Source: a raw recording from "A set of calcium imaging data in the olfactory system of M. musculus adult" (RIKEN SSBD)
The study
In vivo two-photon GCaMP imaging of sensory neurons, their axon terminals in glomeruli, and mitral/tufted cells, comparing activity during nasal airflow and during odors at several dilutions. This is one recording of many and may be uneventful.

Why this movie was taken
To record mitral/tufted cells (dendrites in glomeruli, inferred) expressing GCaMP3 in a living, tracheotomized mouse given guaiacol 1:1000 (inferred from the file label) for 12 s, with artificial sniffing at one cycle per 0.6 s (inferred). Stimulus times were not recorded; odor onset near 55 s is only inferred from other trials in the series. Both panels show the same 497 x 24 µm strip, 0.66 µm per pixel. Top: fluorescence in gray. Bottom: dF/F against the 48-53 s mean: black no change, red +30%, yellow +80%, white +150% or more, blue -25%, cyan -50%. The 265 frames, 0.106 s apart, each average 3 scans and cover 48.0 to 75.9 s of an 81 s recording. The bottom panel is blurred by 4 µm; motion and bleaching are uncorrected.

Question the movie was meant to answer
Does fluorescence in this strip change around the odor exposure or with the sniff cycle, and if so where, when and in which direction?

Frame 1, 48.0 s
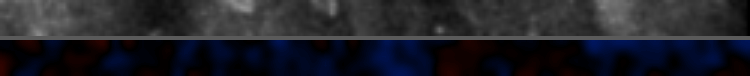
Mitral and tufted cells, the output neurons of the olfactory bulb, are at baseline here, several seconds before the inferred odor onset. Each sends an apical dendrite into a glomerulus, where it branches into a tuft and receives glutamate from sensory axons that share one odorant receptor. Depolarization and spikes let calcium into the dendrite, and GCaMP3 brightens. Local interneurons can oppose this, so a glomerulus may be excited, suppressed or left alone by an odor. Airflow alone can also drive some sensory neurons, which are mechanosensitive in other work, so the artificial sniff may impose a 0.6 s rhythm even in clean air. Guaiacol will test whether odor input adds to, reshapes or silences that activity.

The strip is long enough to cross several glomeruli, since these typically span 50-100 µm in mouse. Resting GCaMP3 fluorescence is uneven: broad, hazy brighter zones are probably dendritic tufts, the darker gaps may be spaces between them or vessels, and a few compact bright spots could be dendrite segments or small somata. Most of the strip sits near its own baseline, with weak, patchy departures, more often slightly below than above. These could be noise, slight movement or sniff phase; one frame cannot separate them, and no glomerulus-sized response stands out.

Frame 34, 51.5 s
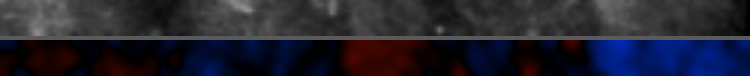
Before the inferred odor, the mitral/tufted tufts in one end region are already beating with the sniff. Their GCaMP3 signal sinks to about 13-17% below baseline and climbs to about 8-12% above it once every 0.6 s, without a pause from 48.0 to 51.5 s, and the raw signal follows. Each airflow pulse probably makes sensory axons release glutamate here, through mechanical stimulation or a trace of odor in the air, and calcium clears partly before the next.

The beating tissue is about 100 µm across and includes the brightest resting zone, which fits one glomerulus or an adjoining pair. Its border is sharp: about 15 µm beyond it the neighbouring tissue varies by only about 2%. Structures hold position and the neighbour stays steady, so movement, including a focus shift common to the strip, is an unlikely cause.

Other regions are less engaged. One zone farther along beats in step at about 5% either way. A mid-strip patch about 50 µm wide drifts from about -8% to +8% by 51.2 s, over several sniffs, so its weak rise is not a sniff response.

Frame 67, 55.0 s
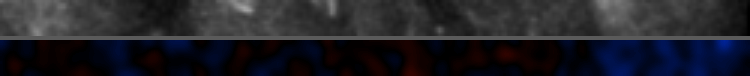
The sniff-driven rhythm continues unchanged in the end-region mitral/tufted tufts, and no odor response has appeared by the inferred onset. From 51.5 to 55.0 s their GCaMP3 signal completes about six more cycles, each falling to about 14-18% below baseline and rising to about 5-9% above it. At 55.0 s it is simply on the falling side of a beat. So regular a cycle, matching the inferred 0.6 s sniff, favours rhythmic airflow input over spontaneous activity or lasting suppression.

The zone that follows the beat weakly still does so, and the tissue directly beside the rhythmic region still hardly moves. Airflow therefore drives some glomeruli far more than others, as expected if their sensory neurons differ in sensitivity to pressure or to odors in the air.

The mid-strip patch wavers on a slower scale: it is low near 52.1 s, up at 52.3-53.1 s, low again until about 54.6 s, then slightly up near 54.9 s. Irregular spontaneous input could do this, as could small focus changes. Elsewhere, departures stay weak and patchy.

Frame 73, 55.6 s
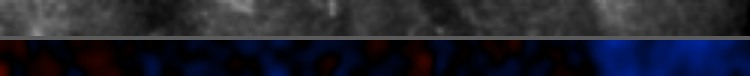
The mitral/tufted tufts in the roughly 100 µm end region complete one more sniff cycle, still without odor input. Their GCaMP3 signal sinks to about 18% below baseline at 55.1 s, rises to about 5% above it by 55.3-55.4 s, then falls to about 13% below by 55.6 s. Dendritic calcium thus rises and falls within one 0.6 s cycle, in step with the airflow pulses that probably drive glutamate release from sensory axons.

Most of the strip, apart from the steady tissue beside the rhythmic region, dips by about 5-7% at 55.1-55.2 s and returns with it, but stays near baseline when the end region falls again. Weaker sniff input probably reaches these glomeruli, and not equally on every cycle. The quick fall is shared by every cycle of this region while its neighbour stays steady, which leaves little room for a focus shift as its main cause. No sustained change marks odor arrival yet.

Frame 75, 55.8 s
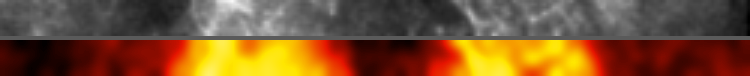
Two groups of mitral/tufted tufts have abruptly been excited, very probably the first guaiacol response. Two zones, each roughly 90-100 µm wide at half height, stand near baseline at 55.6 s and at about +70-85% by 55.8 s. The one farther from the rhythmic end region leads slightly, at about +20% by 55.7 s when the other is at only about +10%. Raw GCaMP3 brightens too, so fine dendritic branches stand out from the haze, while compact spots hold position; movement cannot readily explain this.

Guaiacol carried in by one sniff probably reaches sensory neurons with suitable receptors, and their axons release glutamate together onto the dendrites of their glomeruli. Spikes and NMDA receptors may both admit calcium. Each zone fits one large glomerulus or an adjoining pair.

The tissue between them rises only to about +10%. The rhythmic end region, sharply bordering one responder, reaches about +13%, barely above its usual sniff peak. The strongest airflow rhythm and the strongest odor drive thus occupy different glomeruli so far, although the leading group also carried a weak airflow rhythm.

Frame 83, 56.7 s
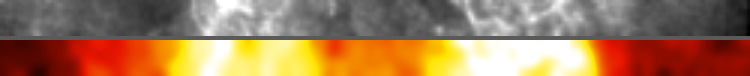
The two strongly excited groups of mitral/tufted tufts now pulse with the sniff, and their second volley tops the first. They reach about +125% at 56.0 s, sag to just under +90% by 56.2 s, then climb to about +133% and +145% at 56.6 s, parts of the group beside the rhythmic region passing +150%. Each inhalation probably delivers another glutamate volley before dendritic calcium and GCaMP3 fluorescence have decayed.

A third, weaker group responds between them: the mid-strip patch, at about +10% at 55.8 s, reaches +50% at 56.1 s, dips to about +40% at 56.3 s and regains +55% by 56.7 s. It rises while its neighbours fall and dips while they rise, so scattered light cannot explain it. Slower receptor activation or recruitment through local circuits could delay it. At the far end, tufts rise only to about +10-20%; the higher values nearer the strong group grade toward it, as out-of-focus light would.

The rhythmic end region still cycles, at about +10 to +25%, its troughs lifted above baseline by weak odor drive or stray light from its neighbour.

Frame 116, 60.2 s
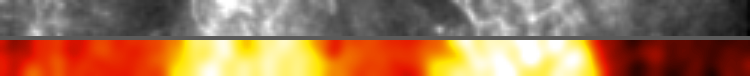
The two strongly driven groups of mitral/tufted tufts hold their guaiacol response as a train of sniff-locked pulses, while another group is slowly recruited. From 56.7 to 60.2 s one strong group swings each sniff between about +70% and +120%, the other, beside the rhythmic region, between about +90% and +140%. Peaks slip by only about 10 points, so repeated sniffs keep renewing glutamate release faster than dendritic calcium clears. The mid-strip patch eases from about +55% to +45%, through receptor adaptation or growing local inhibition, and its weak ripple peaks near the strong groups' troughs.

At the end opposite the rhythmic region, tufts stay near +20% until about 58 s, then climb steadily to about +34% by 60.2 s. A compact dendrite or soma there brightens in place. Slowly facilitating glutamate input, seen in other mouse glomeruli (PMC8059884), polysynaptic excitation or release from inhibition could explain the delay; a local focus shift is less likely, since structures elsewhere keep their pattern.

The rhythmic region keeps beating but its mean falls from about +15% to +5%, and from 58.7 s its troughs dip just below baseline. Its swing is smaller than before odor.

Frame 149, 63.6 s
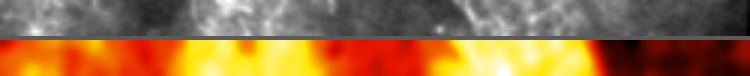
The guaiacol response is being redistributed: the late-recruited group of mitral/tufted tufts keeps strengthening while the early groups pulse on with only a slow decline. The late group, at the end opposite the rhythmic region, climbs steadily from about +35% to +55%, with small foci above +70%. It now ripples with the sniff in opposite phase, peaking near 62.3, 62.9 and 63.4 s as the strong groups reach their troughs. A common focus movement or stray light would move them together, so late-group cells probably fire at another sniff phase, through delayed excitation or inhibition timed by the strong glomeruli.

The strong groups swing between about +60% and +110%, and between about +80% and +130% beside the rhythmic region; their sniff averages slip by less than 10 points. The dip at 63.0 s is an ordinary trough. The mid-strip patch eases from about +45% to +33%. Receptor adaptation, depressed glutamate release or local inhibition could cause these slow losses.

The rhythmic region beats in step with the strong groups, between about -10% and +11% around baseline, so its initial lift has faded while its neighbour stays bright.

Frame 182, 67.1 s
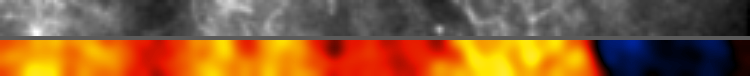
The early guaiacol response persists with a slow decline, while the late-recruited mitral/tufted group levels off. The strong group beside the rhythmic region still peaks at about +130% near 64 s and +120% at 66.8 s, with troughs near +75-80%; the other peaks at about +105% and then +100%, with troughs near +55-60%. At 67.1 s both are in a trough, so their low values there are sniff phase rather than a failing response. Adaptation or inhibition has cost each group only about 5-10% of its peak.

The late group averages near +58%, with foci near +80-90%, and swings between about +50% and +70% in opposite phase to the strong groups. Its cells probably receive excitation later in the sniff, or inhibition when the strong glomeruli are most active. The mid-strip patch wavers between about +25% and +40%.

The rhythmic region beats from about -6 to -12% up to about +10% on every sniff, in step with the strong groups. Its swing remains smaller than before odor, so odor may be damping airflow input there; its troughs are no deeper than before, so lasting suppression is not established.

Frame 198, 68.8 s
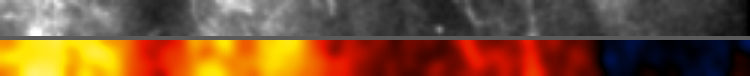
Guaiacol input has probably just ended, and each mitral/tufted group reacts differently. The strong group beside the rhythmic region makes a last full sniff peak of about +120% at 67.3 s. It then misses its next rise and falls to about +35-40% by 68.3 s and +20-25% by 68.8 s. Counting 12 s from the first response gives about 67.7 s, which fits odor offset. The mid-strip patch sinks from about +30% to +15%.

The rhythmic region now swings from about -16% to +20% within 0.2 s, so airflow clearly continues. Its swing exceeds both the reduced one during odor and the one before it, which suggests that odor had damped this input, perhaps by inhibition or by engaging the same receptors.

The other strong group drops to about +30% at 68.2 s, then rebounds to +65% by 68.8 s, while the late group jumps from about +60% to +77% near 68.0 s and reaches +80%. Release from odor-driven inhibition could produce such off-responses, and mouse mitral/tufted glomeruli that respond mainly after odor are known (PMC13066794); bleaching or one common focus shift would not act this way.

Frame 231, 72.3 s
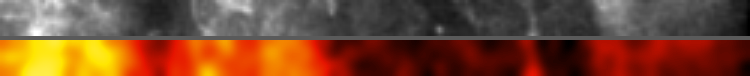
With guaiacol apparently gone, the mitral/tufted groups shut down on very different schedules. The strong group beside the rhythmic region decays from about +20-30% to +10%, and the mid-strip patch returns nearly to baseline. The other early group completes its rebound at about +80% by 69.6 s, holds near +75% until about 70.7 s, then fades to about +50-55%. The late group stays near +75-85%, easing slightly at the end.

The rebound is a fresh rise and lasts for seconds, so slow GCaMP3 decay cannot explain it. It also ripples with the sniff in nearly opposite phase to the rhythmic region, whereas during odor that group beat almost in step with it. A simple remnant of the odor drive should have kept its timing; airflow-timed inhibition acting on prolonged off-excitation, or activity of different cells, could reverse it. Lingering odor on certain receptors remains possible.

Within the fading group, one thin process keeps about +20-35% and holds position, probably a dendrite that clears calcium slowly or belongs to a still-active cell. The rhythmic region now swings from about -3% to +28% every sniff, so its mean and its swing both exceed their pre-odor values.

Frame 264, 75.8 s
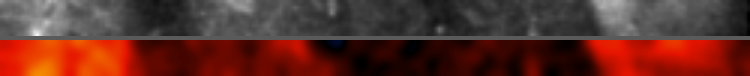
The prolonged activity after guaiacol is now winding down, and the mitral/tufted groups are returning toward baseline one after another. The outlasting early group fades from about +50-55% to about +15% at 75.8 s, its ripple still opposite in phase to the rhythmic region. The late group eases from about +72% to +60% by 75.4 s, then loses another 20 points within 0.3 s, reaching about +40%. Raw GCaMP3 dims with it and structures hold position, so calcium in these dendrites probably fell quickly; the drop is larger than the usual ripple, but too recent to call lasting. Both groups clear far more slowly than the first one did at odor offset, so residual odor or slowly failing excitation probably sets the pace. That first group stays near baseline, and its slow thin process has dimmed to about +10%.

The rhythmic region beats steadily, from about -2 to -6% up to about +27-29% on every sniff. Airflow drive there thus remains stronger than before odor, when peaks reached about +10%. Its sharp border stays put, so a lateral shift is unlikely; lasting release from inhibition or a change in receptor sensitivity could explain the gain.

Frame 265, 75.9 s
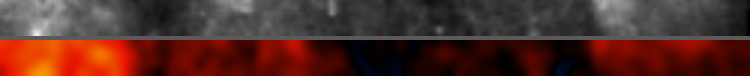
The mitral/tufted tufts in the rhythmic end region drop from about +24% to +12% within one 0.1 s step, and their raw GCaMP3 signal dims behind the same sharp border. This is the falling side of another sniff cycle, as dendritic calcium drops between airflow-driven glutamate volleys. Falls this steep have recurred on every sniff without displacing any structure, so a focus movement need not be invoked.

The late group does not share the fall: it stays near +40%, holding the level to which it has just dropped. Its prolonged activity is therefore not a simple copy of this airflow beat, although one step cannot show whether it has stopped rippling. The outlasting early group stays near +13%, and the first group to collapse remains near baseline, with small patches slightly below it, within frame-to-frame flicker. The movie thus ends with the sniff rhythm still running in one region and a slow after-response, of unknown cause, unfinished in another.

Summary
Mitral and tufted cells send dendritic tufts into glomeruli, where sensory axons excite them and local interneurons can restrain them. Their calcium, reported by GCaMP3, showed at least four behaviours along this strip. Before odor, tufts in one end region beat every 0.6 s, from about -16% to +9%, matching the inferred sniff. At 55.7-55.8 s two other groups were abruptly excited, very probably by guaiacol. They pulsed with each sniff, peaking at about +125-145% early and still at about +100-120% at 67 s. A weaker mid-strip group followed at 55.9-56.1 s and slowly faded. A group at the opposite end rose to about +20%, then from about 58 s climbed to nearly +60%, rippling in opposite phase to the strong groups. Near 68 s, about 12 s after the first response, the strong group beside the rhythmic region collapsed, whereas the other dipped and rebounded to about +80% and the late group rose to a similar level. Both then declined, the late group dropping abruptly to +40% in the last half second.

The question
Yes: fluorescence changes both around the odor and with the sniff, although stimulus times were not recorded. The odor-related change is mostly upward: absent at 55.6 s, strong in two zones by 55.8 s, sustained for 12 s, then unevenly lost. Three other guaiacol recordings of this field show the same sequence in the same places, with responses starting between 55.5 and 56.8 s and collapsing about 12 s later each time. The sniff-related change runs through the whole movie. It is strongest before odor in one sharply bordered end region and, during odor, in the two strong groups, where it swings by about 50 points. Structures hold position and, before odor, the tissue just across the border stays steady, so movement is an unlikely cause. Lasting odor-evoked suppression below baseline is not established.

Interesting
1. Two groups outlast the inferred odor by several seconds, while the strongest group loses most of its signal within about a second, so slow GCaMP3 decay is not the reason. The rebounding group also reverses its timing: its sniff ripple after odor is nearly opposite to that during odor, in all four recordings. Off-excitation released from inhibition, as proposed for mouse glomeruli that respond after odor (PMC13066794), fits; lingering odor on some receptors is not excluded, since glutamate input can also decay slowly (PMC8059884). Imaging sensory axon terminals in the same glomeruli, with odor concentration measured, would separate them.

2. The rhythmic region hardly responds to guaiacol, yet its sniff swing shrinks by roughly a third during odor and afterward grows to about a quarter above its earlier size, in all four recordings. Stray light from the neighbour, which pulses nearly in step, should have enlarged the swing, so the damping is probably real. Inhibition from active glomeruli or competition at shared receptors could cause it. Clean-air trials, absent here, and blocking local inhibition would test this.

3. The group recruited last strengthens while the early groups slowly weaken, and it peaks when they are at their troughs, so guaiacol's pattern changes across seconds and within each sniff. I am confident of both trends, which repeat across recordings, but not of their cause: facilitating sensory input, polysynaptic excitation or timed inhibition. Varying concentration and duration while imaging axons and tufts together would show whether the delay begins in the nose or the bulb.

